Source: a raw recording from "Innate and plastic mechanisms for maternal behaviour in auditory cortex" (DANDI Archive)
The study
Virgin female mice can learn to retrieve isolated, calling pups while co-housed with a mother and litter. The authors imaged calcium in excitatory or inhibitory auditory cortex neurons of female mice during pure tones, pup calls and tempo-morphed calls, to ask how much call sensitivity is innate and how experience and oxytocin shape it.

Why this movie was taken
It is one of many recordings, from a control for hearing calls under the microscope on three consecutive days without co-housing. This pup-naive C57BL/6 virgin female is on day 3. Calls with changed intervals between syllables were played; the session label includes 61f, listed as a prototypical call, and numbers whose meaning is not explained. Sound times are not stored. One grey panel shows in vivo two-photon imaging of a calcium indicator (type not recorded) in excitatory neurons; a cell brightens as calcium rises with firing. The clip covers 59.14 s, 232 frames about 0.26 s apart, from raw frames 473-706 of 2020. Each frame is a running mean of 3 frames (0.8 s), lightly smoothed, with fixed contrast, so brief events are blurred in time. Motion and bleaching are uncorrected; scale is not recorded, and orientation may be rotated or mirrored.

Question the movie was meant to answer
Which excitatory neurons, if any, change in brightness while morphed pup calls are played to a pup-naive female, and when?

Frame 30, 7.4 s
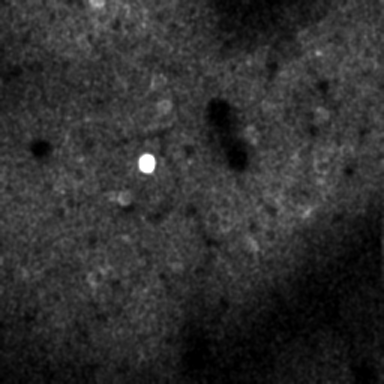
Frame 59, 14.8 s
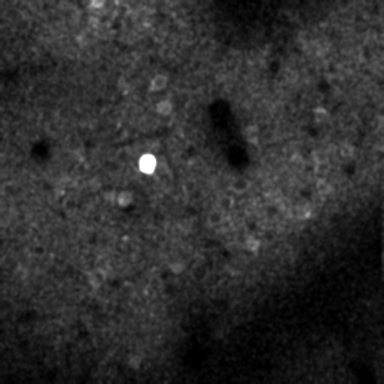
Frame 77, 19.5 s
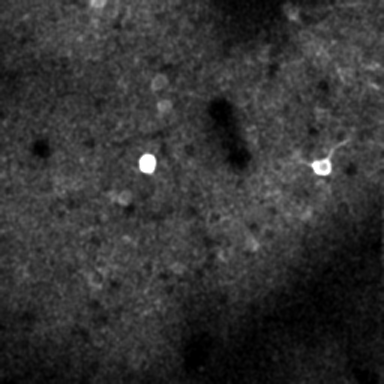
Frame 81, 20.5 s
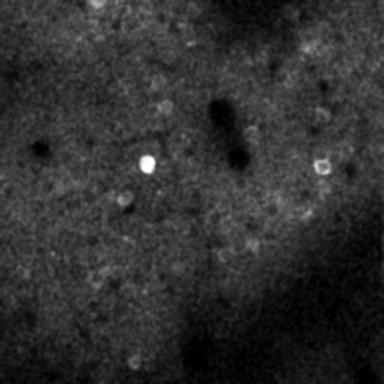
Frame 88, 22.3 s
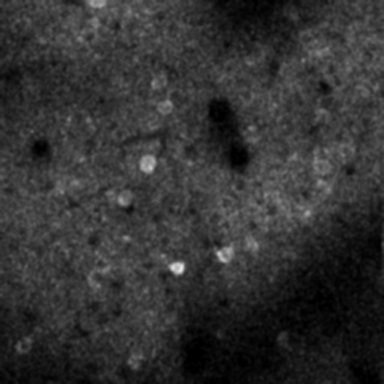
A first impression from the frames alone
The flank neuron's supposed distal dendrite brightens when its soma is quiet and stays weak in several of its strong bursts. Seen: the segment that lights with the flank neuron's process at 58.6 s lies, within visual accuracy, on a faint punctum present all through the clip. That punctum flares at 6.7, 10.0 (strongest) and 16.9 s while the flank soma is dim. It is weak at 28.7 and 33.8 s, when the soma is near or at saturation. The earlier notes assigned this segment to the flank neuron and treated the 10.0 s flare as another neuron's. Established: dendritic branches can produce local calcium spikes without somatic bursts, and back-propagation into branches can vary. Inference: either this branch is active independently of its soma, or a process of another neuron crosses there and the two shared appearances (first half second and 58.6 s) include chance. Both readings change the dendrite assignment.

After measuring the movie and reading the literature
Flaring "dendrite" spot probably another neuron's cell body
A bright dot that seemed to be one neuron's dendrite lighting up on its own lies, in two other recordings of the same mouse, on a second neuron's cell body, so its two clear flares probably come from that second cell.

The first reader saw a small segment at the end of one neuron's process flare while that neuron's soma was quiet, and offered two readings: independent dendritic activity, or a process of another neuron. The measurements favour another neuron, probably its cell body rather than a process. No depth stack exists, so this stays an inference.

Two of three flares are clear. The punctum at (126, 238) px goes from about 590 to 1341 units at 10.0 s and 1546 at 17.4 s with the flank soma at its floor; 6.7 s is marginal. It does not rise in 4 of 7 strong soma bursts and rises by no more than 2.2 SD in the other three. The flares are compact, whereas the 58 s segment is a streak joined to the flank soma by a faint line and extending left of the punctum; its end and path do not clearly brighten in either flare.

The main evidence is from two other recordings of the same field, one from the same day and one from the day before. In 2 of 2, a cell-sized active object covers this spot. When quiet it shrinks to the same punctum, within a pixel on the same day and about 1.4 px on day 2, and it does not follow the flank soma. In the main clip's two flares the dimmer side of that cell also rises, more than in 99.6% of the same mask placed elsewhere, on the sides where the cell extends.

Some tests do not help. A blurred point fits the flares as well as the cell's footprint does (0.91 against 0.89-0.90), and the slope between the cell's bright pole and dim side persists without the flares. A bouton or fine process over the soma is therefore not excluded.

The 58 s streak is most simply the flank neuron's dendrite passing the second soma in projection, but its far end brightens in only 1 of 12 flank bursts (1 of 7 here, 0 of 5 elsewhere), and part of it overlaps the second cell. Why it is absent in other bursts is untested: the image shifts sideways at 0 and 58 s, but the plane proxy was inconclusive and soma saturation hides burst size.

Processing could not have made the flares: shifts are under 0.5 px then, and a three-frame mean only blurs them. Projection is the likely source of the mistake, since one optical plane puts a dendrite and a near-silent soma at one place, and a one-minute excerpt in which that cell barely fired hid its identity.

Misassignment between neighbours is known (PMC8815790), and soma-independent activity in upper-layer dendrites is reported as rare (PMC6821494). The source paper could not be opened. The finding corrects one assignment and adds no new dendritic biology.

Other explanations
1. A bouton, thin process or dendrite of another neuron over that soma: about 0.10. For: most flare signal is in the core and a point-like Gaussian fits equally well (0.91 v 0.90). Against: crescent rise above the spatial null (0.4% of placements), and the core is a fixed part of the cell's image in 2 of 2 other movies.
2. Local calcium event in the flank neuron's branch with soma silent: about 0.04. For: the spot lies within about 4-5 px of the 58 s streak. Against: path and left end stay dark in both flares and a cell-sized active object sits there.
3. Motion, averaging or contrast artefact for the 2 flares: about 0.01. Shifts at the flares are below 0.5 px and the signal doubles over several frames.
4. For the 58 s streak: co-activity of the second cell or a third process. Not excluded, about 0.15. For: correlation of the 58 s image with the cell footprint is 0.53, the crescent rises 3.7 SD, and the far end lights in only 1 of 12 flank bursts. Against: continuous line to the flank soma, extension beyond the cell, core rise only 1.9 SD. The early appearance (0-1 s) is equally ambiguous: 0.62 with the cell footprint, 0.37 with the 58 s streak; left end 0.9 SD.

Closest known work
Nearest: PMC8815790 (opened at passages). Two-photon traces contain false transients from neighbouring cells and dendrites, recognisable by spatial profile. Same: an event assigned to the wrong neuron. Differs: there dendrites and neighbours contaminate a soma trace; here a near-silent soma was read as a dendrite. Nothing is left as new beyond this one assignment.
PMC6821494 (opened at passages): soma-independent activity in L2/3 dendrites is barely above the false-positive rate, and small axial motion can mimic lateral shift of thin dendrites. Same question, but with three-dimensional imaging and a soma reference.
PMC7318612 (opened at passages): micron-scale z-shifts alter brightness of small structures.
PMC6664352 (opened at passages): review, background only.
PMC6974354 (abstract only): high somato-dendritic coupling in L5.

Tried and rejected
Whole-image footprint correlation as proof of a soma: rejected, since a free Gaussian does as well. Crescent-core slope as decisive: weakened, since it persists without the flares. Image-similarity z-proxy: dominated by closeness in time, inconclusive. Mid-dendrite disk (148, 250): off the path, replaced by a line ROI. Proximal spot near (163, 256) lights at about 23 and 44 s and may be a separate structure, so proximal signal at 23 s is not taken as dendrite. Not possible: raw 2020 frames, depth stack, sound times.

